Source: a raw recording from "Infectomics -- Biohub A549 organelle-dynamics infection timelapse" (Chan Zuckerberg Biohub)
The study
Live A549 human lung adenocarcinoma cells carrying a fluorescent organelle reporter are imaged over time on Mantis, a combined label-free and light-sheet microscope, uninfected or infected with a flavivirus. With this marker the archive lists uninfected and dengue (MOI 5) wells.

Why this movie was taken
It is one of 12 uninfected control fields (wells B1 and B4), for comparison with the dengue wells; no virus or vehicle was added. It was not chosen for what it shows, and fields of one well may overlap. Top panel: fluorescence, green = TOMM20 (mitochondria), magenta = mCherry viral infection sensor. From general knowledge, such sensors are anchored in the endoplasmic reticulum and move into the nucleus when the viral protease cuts them. Bottom panel: label-free phase of the same field, one plane. 50 frames, 28 min apart, from 4.5 to 27.37 h after the other wells were infected; 0.189 µm per pixel. Neither fluorescence channel was recorded in frame 11. Fluorescence is a projection that may not span the cells' full depth, shown at gamma 0.7 with fixed contrast; bright parts can saturate. Bleaching, drift and focus are uncorrected.

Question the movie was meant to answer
Without virus, how do the cells, their mitochondria and the sensor signal look and behave over about 23 h?

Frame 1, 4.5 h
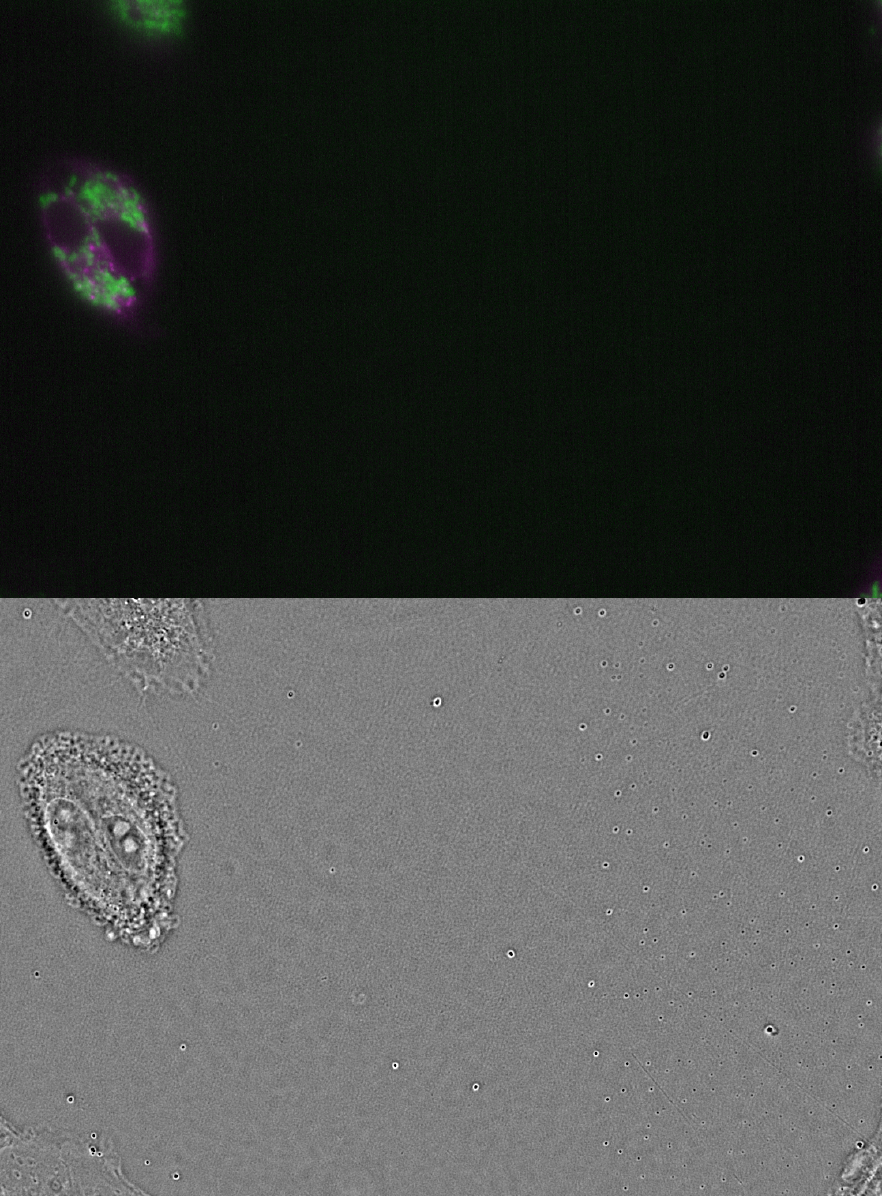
These are A549 lung adenocarcinoma cells, flat, motile epithelial cells growing here at very low density. TOMM20, a receptor of the protein import complex in the mitochondrial outer membrane, marks a network that normally fuses, divides and travels along microtubules. The mCherry sensor is thought to sit on the endoplasmic reticulum until a flavivirus protease cuts it and frees the reporter to enter the nucleus, as in a published reporter of this design (PMC9640912). With no virus present, the field tests how far mitochondria, sensor and cell behaviour change by themselves, through migration, division or stress.

The one complete cell holds two nuclei, each with prominent nucleoli in phase. It may be a binucleate cell or two tightly apposed daughters, since no boundary between them can be made out. Its mitochondria crowd as short rods and clumps into the cytoplasm at both ends of the nuclear pair and between the nuclei, leaving the granule-rich margin nearly empty. The sensor outlines both nuclei and forms brighter spots among the mitochondria, while the nuclear interiors stay dark, as expected for uncut, membrane-anchored reporter. The spread cell at the lower left edge shows almost no signal of either marker, but only its thin, organelle-poor lamella is in view, so its expression cannot be judged.

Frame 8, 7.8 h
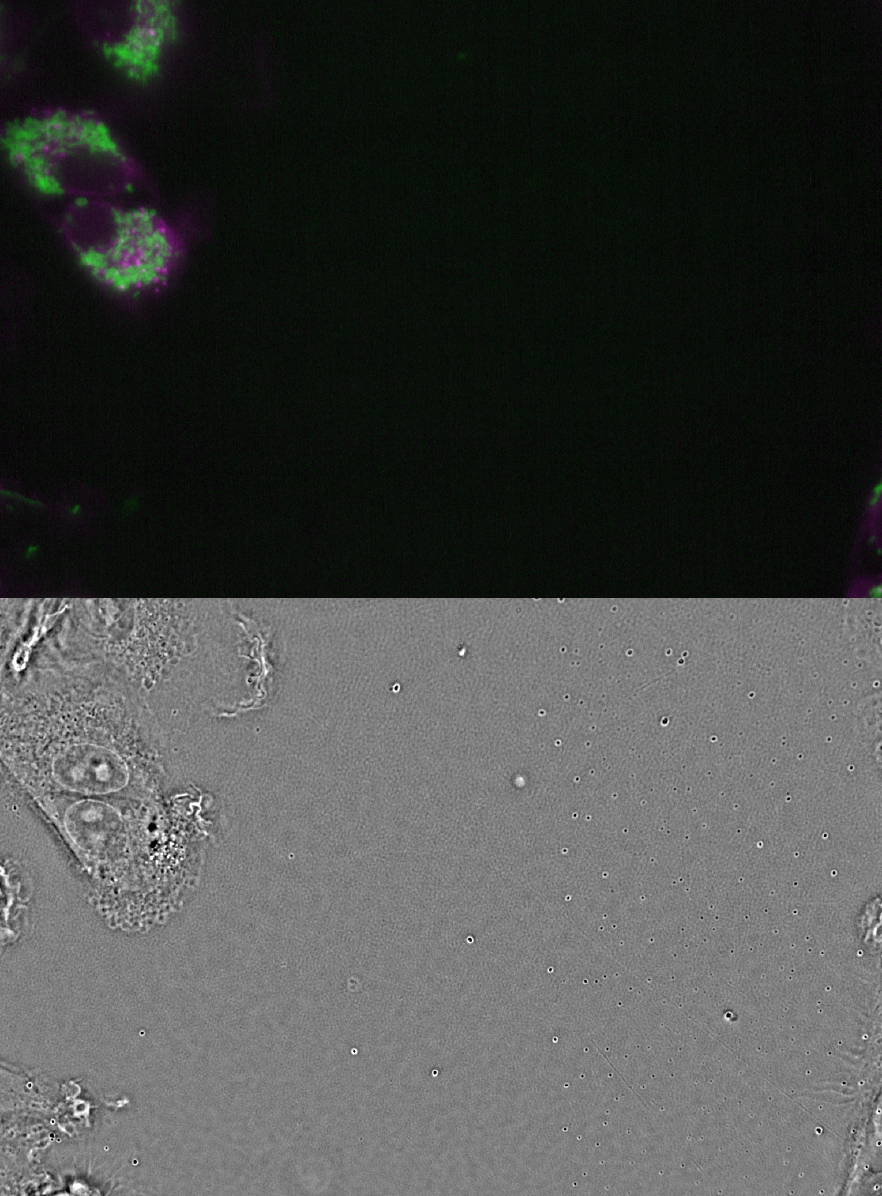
The paired nuclei swing about a quarter turn around each other while their cytoplasm flattens and spreads. By 6.4 h each nucleus has its own mitochondrial mass on the side away from its partner, and few mitochondria remain between them. This favours two tightly apposed cells, perhaps recent daughters, each polarising outward, although a binucleate cell is not excluded. From 6.4 h the lower partner holds a ruffle at its free edge, probably driven by actin, with vesicles gathering behind it, possibly from membrane uptake.

The upper neighbour also pushes out a broad, ruffled lamella. The spread cell at the lower left reveals long mitochondrial filaments by 6.8 h, then pulls its lamella in sharply. By 7.3 h its edge is smooth and thick, fine retraction fibres mark where it had adhered, and its mitochondria are mostly short rods. This could be contraction or rounding for mitosis; most of the body lies outside the field. Beside it, a different cell pushes a ruffled front in from the left edge by 7.8 h, with a few mitochondria behind it.

The sensor stays out of the nuclei throughout, so this remodelling happens without visible sensor cleavage.

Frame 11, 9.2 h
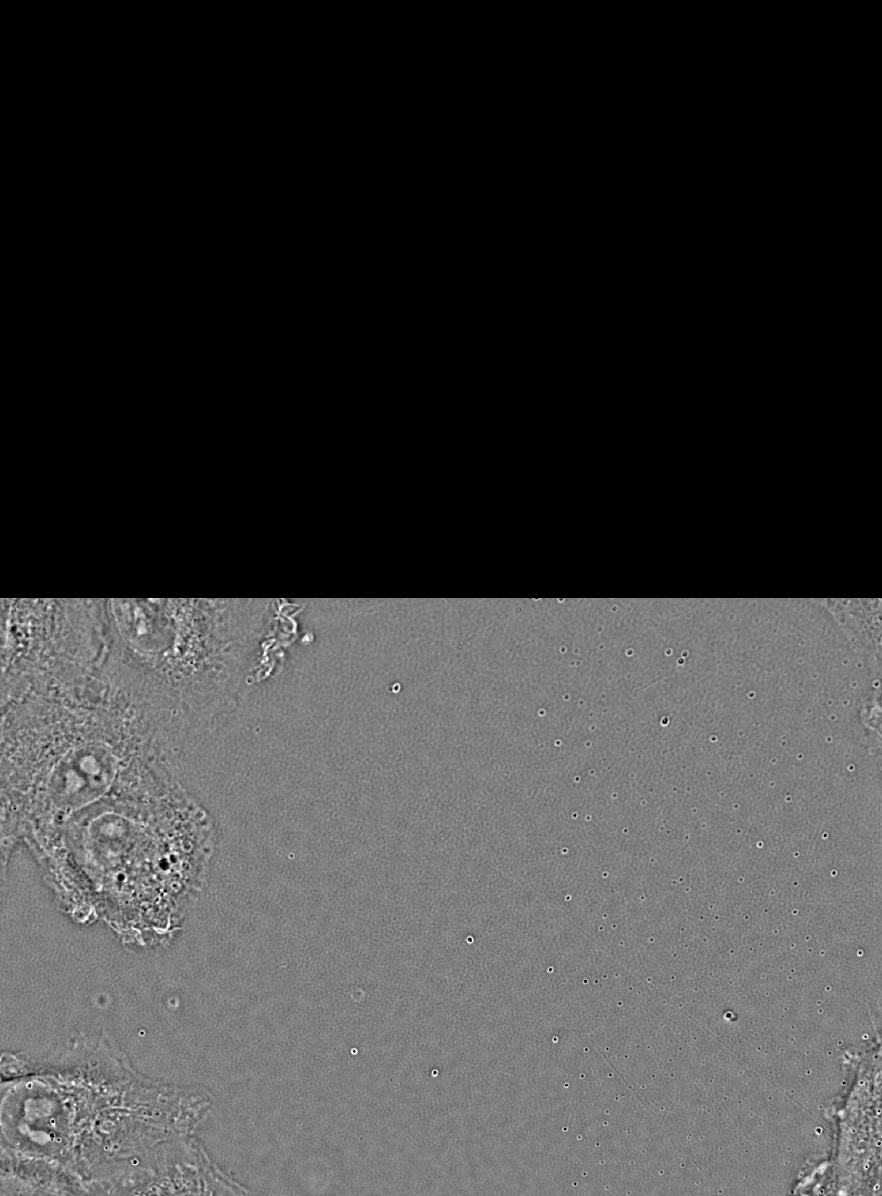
The cell that pushed in at the left edge now migrates into the open space and brings its organelles with it, becoming the main lower-left cell. Its front advances by roughly 10 µm between 7.8 and 8.2 h, then its mitochondria, sensor spots and finally its nucleus come into view. One long mitochondrial filament reaches ahead toward the front at 8.2 and 8.7 h, probably carried along microtubules. Below it, the previously retracted cell, or a daughter of it, is spread again by 8.2 h, with its own mitochondrial mass and bright vesicles.

The lower partner of the pair shifts its ruffling from its side to its lower end by 8.2 h, so its protrusive activity is being relocated. Its mitochondria spread over the area of its nucleus by 8.7 h. The vesicles behind its edge look dark where dense nucleoli look bright, which suits fluid-filled macropinosomes, though focus could mislead. Only a few thin mitochondria lie along the seam between the nuclei, which still fits two cells.

The upper neighbour's ruffle fades, then re-forms by 9.2 h. Nuclei show only faint sensor haze through 8.7 h, without visible accumulation; at 9.2 h fluorescence was not recorded.

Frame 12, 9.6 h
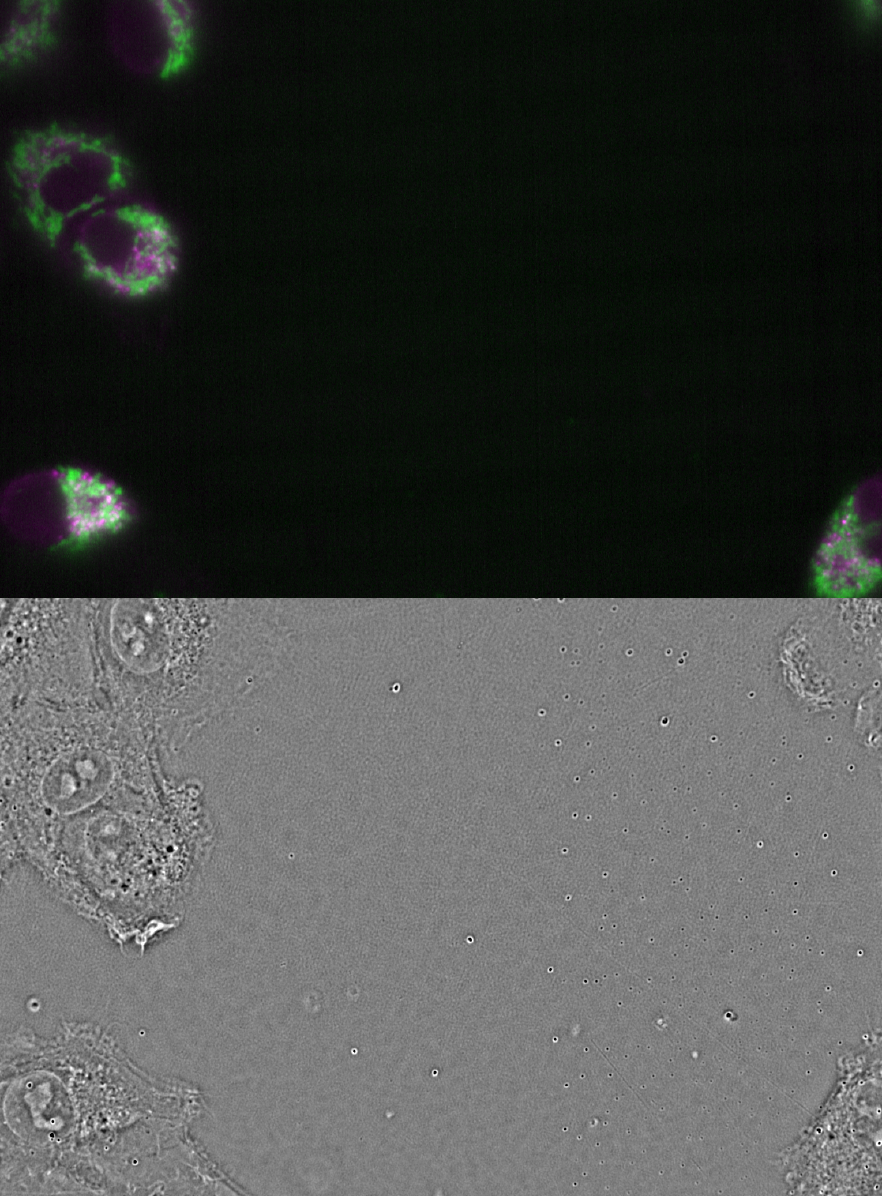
With fluorescence back, the lower-left cell has a clear front-rear organisation: its visible mitochondria and sensor spots are packed between the nucleus and the advancing edge. In other migrating cancer cells, mitochondria are actively moved into the leading edge and raise ATP there (reviewed in PMC6609229); whether they serve that here is a guess. The upper neighbour shows a similar crescent facing its lamella, whose thick ruffle has flattened as the sheet spreads.

In the pair, mitochondria nearly ring the upper nucleus, while the lower partner keeps most on its outer side, with sensor spots among them. Thin mitochondrial strands run along the seam, one beside each nucleus, compatible with two apposed cells. The lower partner's end ruffle sharpens into folds. At right, one cell pushes in a ruffled lamella and another advances.

The lower-left nucleus shows a diffuse sensor haze, much weaker than the cytoplasmic spots. Without virus, this is probably overlying membrane or baseline signal, and warns against reading any nuclear haze as cleavage.

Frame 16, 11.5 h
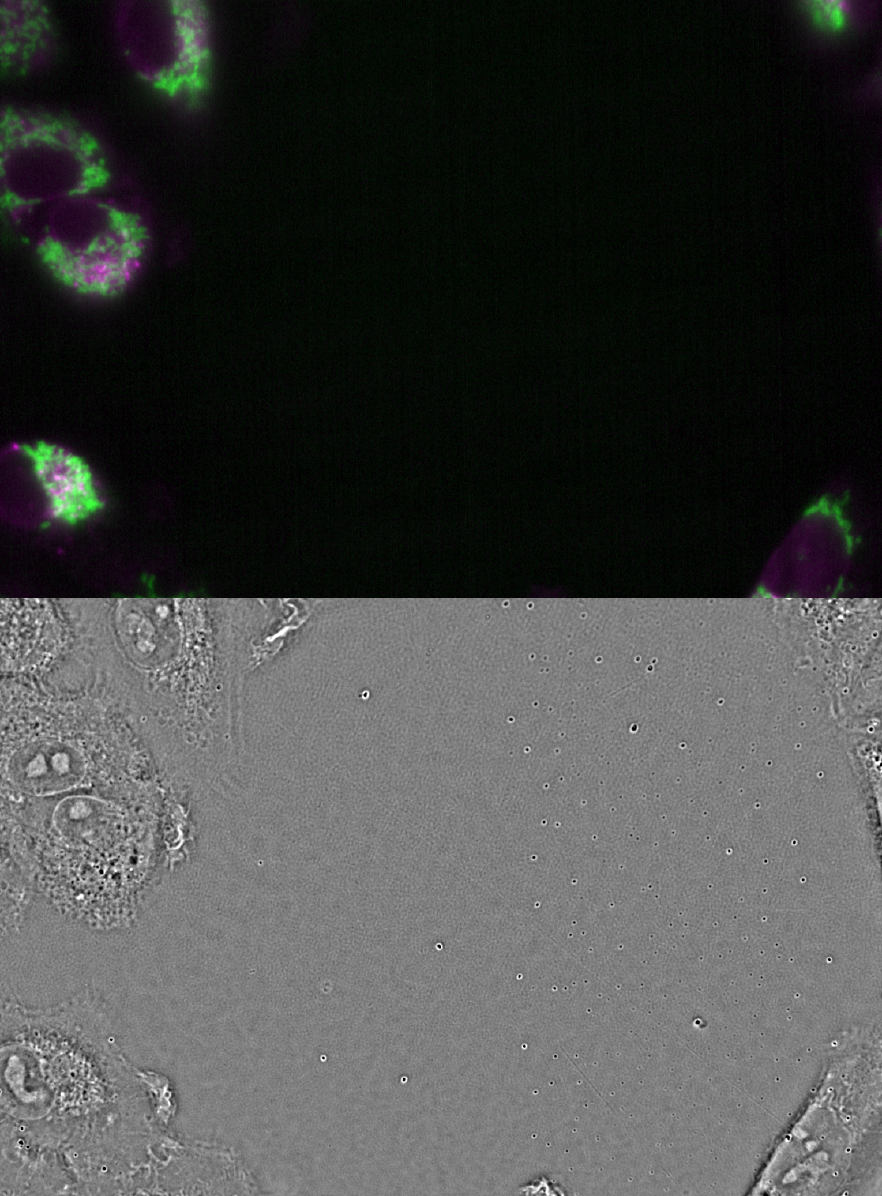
Actin-driven protrusion keeps relocating in these cells, and little of it becomes lasting travel. The lower partner's end ruffle collapses by 10.1 h, its margin rounds off, and by 11.5 h a new ruffle stands on its side; the pair otherwise keeps its place relative to the lower-left cell. The upper neighbour forms a large edge ruffle, loses it by 11.0 h and builds another by 11.5 h, while its nucleus advances roughly 7 µm relative to the pair.

In the lower-left cell, mitochondrial rods reach into the lamella and beside the nucleus at 10.1 h. They are mostly missing again by 11.0 h, through retraction or because the projection misses the thin periphery. At lower right, a narrow, sharp-edged cell with mitochondria near its upper tip now occupies the border, probably after pulling in its lamella.

The sensor traces the lower-left nucleus as a rim at 10.6 h, supporting a nuclear-envelope contribution to the haze. Similar haze over the lower-right nucleus therefore needs no cleavage.

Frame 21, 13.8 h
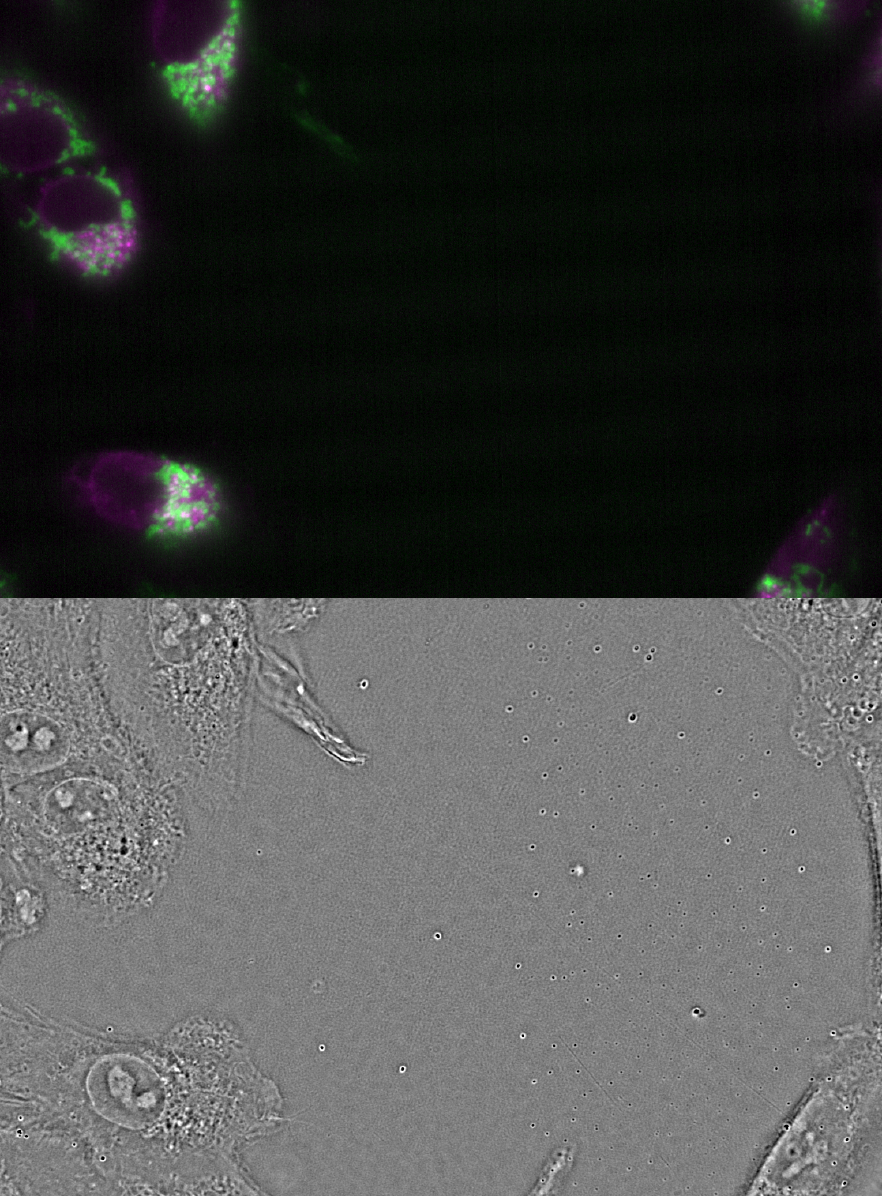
The lower-left cell now travels persistently. Its nucleus advances roughly 20 µm, in uneven steps, while front ruffles at 12.4 and 13.4 h each give way to a flatter lamella. Mitochondria and sensor spots stay packed ahead of the nucleus throughout, as expected if microtubules hold organelles along the migration axis. Its TOMM20 dips by 13.4 h and partly recovers by 13.8 h, which suits focus better than bleaching.

In the pair, the nuclei move about 3 µm apart and the mitochondrial strands along the seam are mostly lost by 12.4 h, compatible with two cells. The lower partner's mitochondria draw in to a cap with arms around its nucleus.

The upper neighbour's margin folds into a dense seam by 13.4 h, carrying faint TOMM20 strands; by 13.8 h a narrow, folded process roughly 30 µm long stands out beside it. The process is probably that folded margin swung outward, though its base lies close to the field edge. The faint strands within it suggest that some mitochondria were carried along.

Sensor still rims the lower-left nucleus with only weak haze inside, so active migration here gives no cleavage-like nuclear accumulation.

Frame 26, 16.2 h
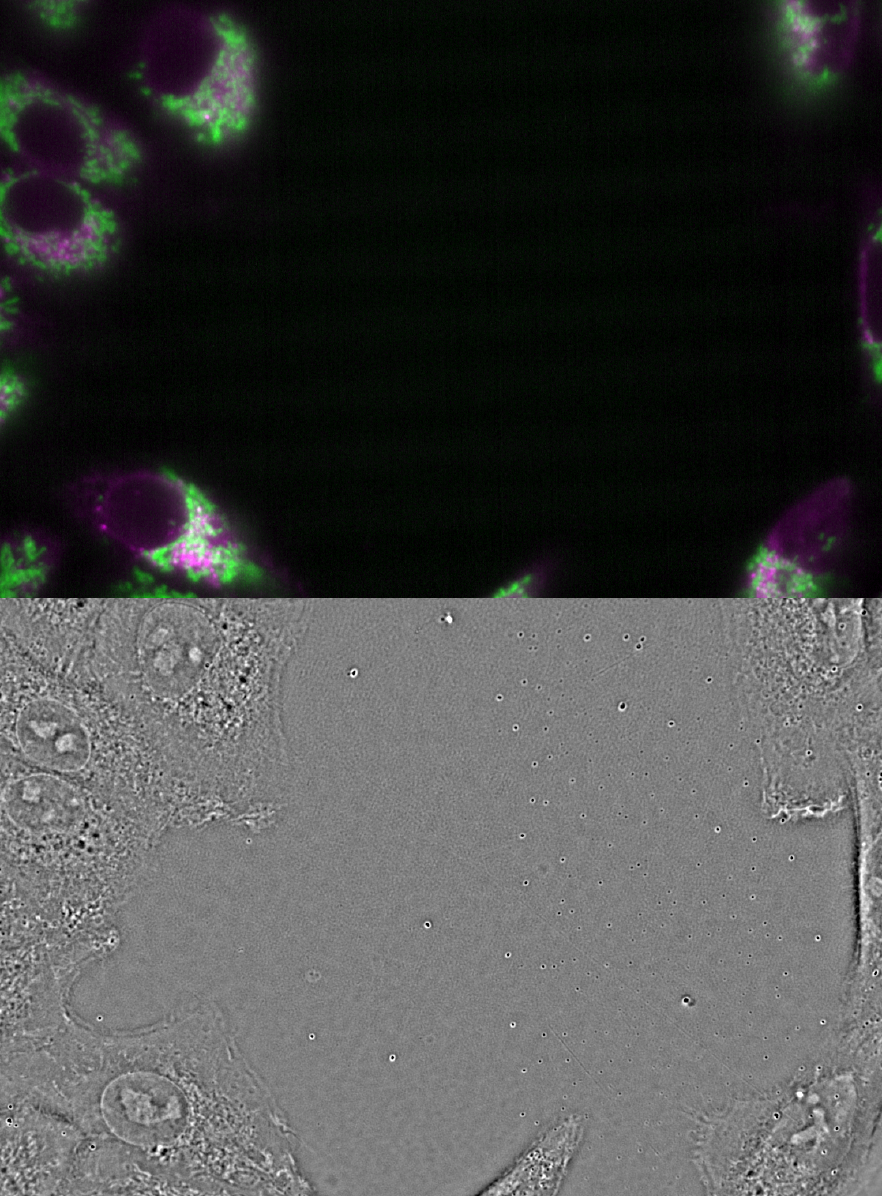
The cells around the gap keep advancing, and the lower-left migrant changes course. Its nucleus moves only about 6 µm, roughly a third of its previous advance, and now travels diagonally. After ruffles at its front near 15 h, its mitochondria and sensor spots stretch toward the new lower-right front, suggesting that the microtubule-organised cytoplasm is turning with the protrusion. Behind it, a cell at the lower-left edge shows a thick, smooth, rounded margin with short mitochondria at 15.7 h, yet lies flat again at 16.2 h; division or transient contraction could explain this, as only its edge is in view. Further cells bring mitochondria in between the pair and the migrant.

The folded process beside the upper neighbour is gone within 28 minutes, leaving a rounded, ruffled lamella, so it was short-lived; retraction is likely. The upper-right cell brings its mitochondria and nucleus into view behind a ruffled lamella, and another cell pushes up from below.

The paired nuclei rotate and draw about 3 µm closer, so their separation was transient. TOMM20 brightens again after 14.8 h, as focus changes would produce. The sensor still outlines dark nuclei, giving no sign of cleavage.

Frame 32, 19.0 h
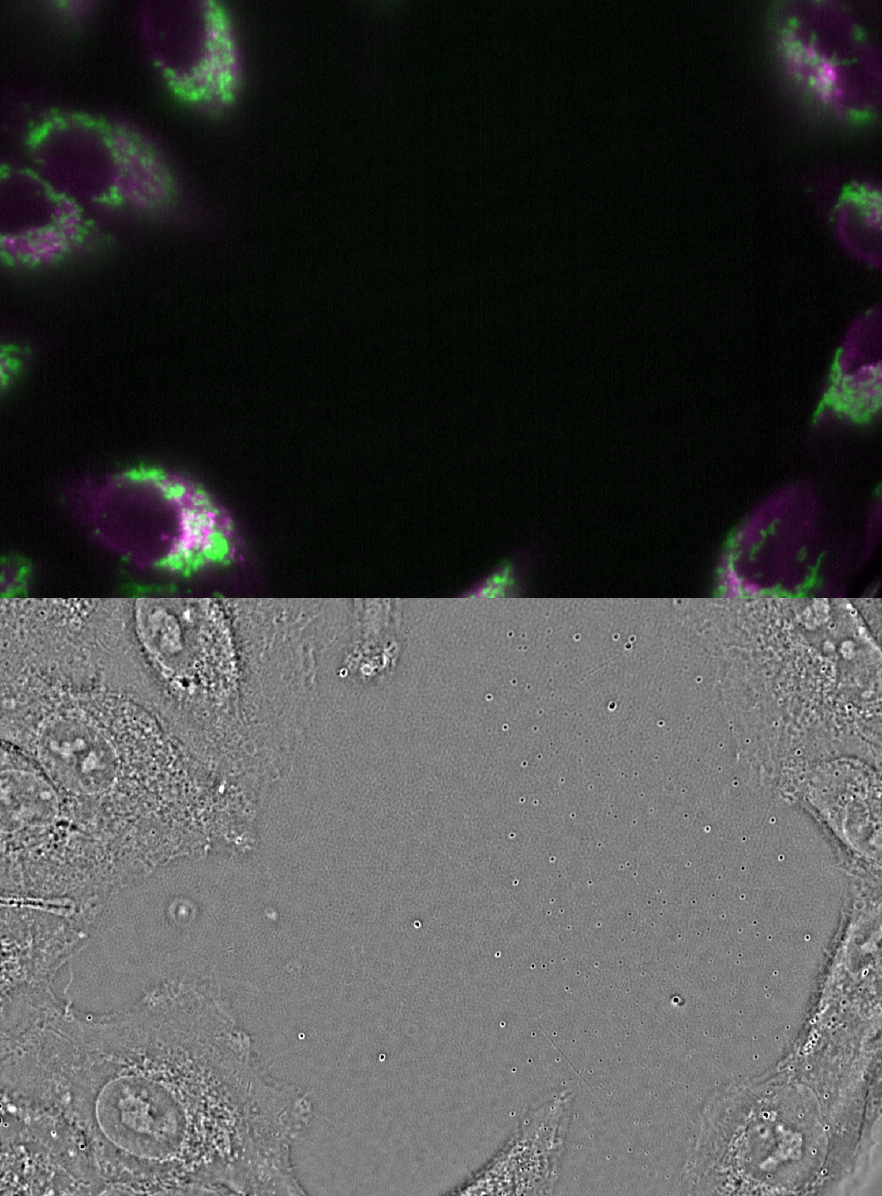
A cell at the right edge probably divides. It rounds up by 17.1 h, gives way to two adjoining cells within 28 minutes, and these spread by 19.0 h, each with a nucleus and a mitochondrial cap facing away from its partner. Only its edge was in view, so cleavage itself was not seen. That arrangement resembles the left pair at 6.4 h and lends support to those being daughters.

In that pair the nuclear axis turns about 45° while their spacing holds near 12 µm. The upper nucleus advances roughly 6 µm behind a ruffling front, with mitochondria and sensor concentrated ahead of it, while its partner barely moves. Such separate polarity favours two cells.

The lower-left migrant stalls: its nucleus advances about 4 µm by 17.1 h but slips back to within about 2 µm of its start, while its lamella broadens and its mitochondria draw back into a clumped crescent. Its turn therefore did not become lasting travel. The upper neighbour's body narrows abruptly by 19.0 h, probably through contraction.

Nuclear sensor haze stays weak, even in the new pair.

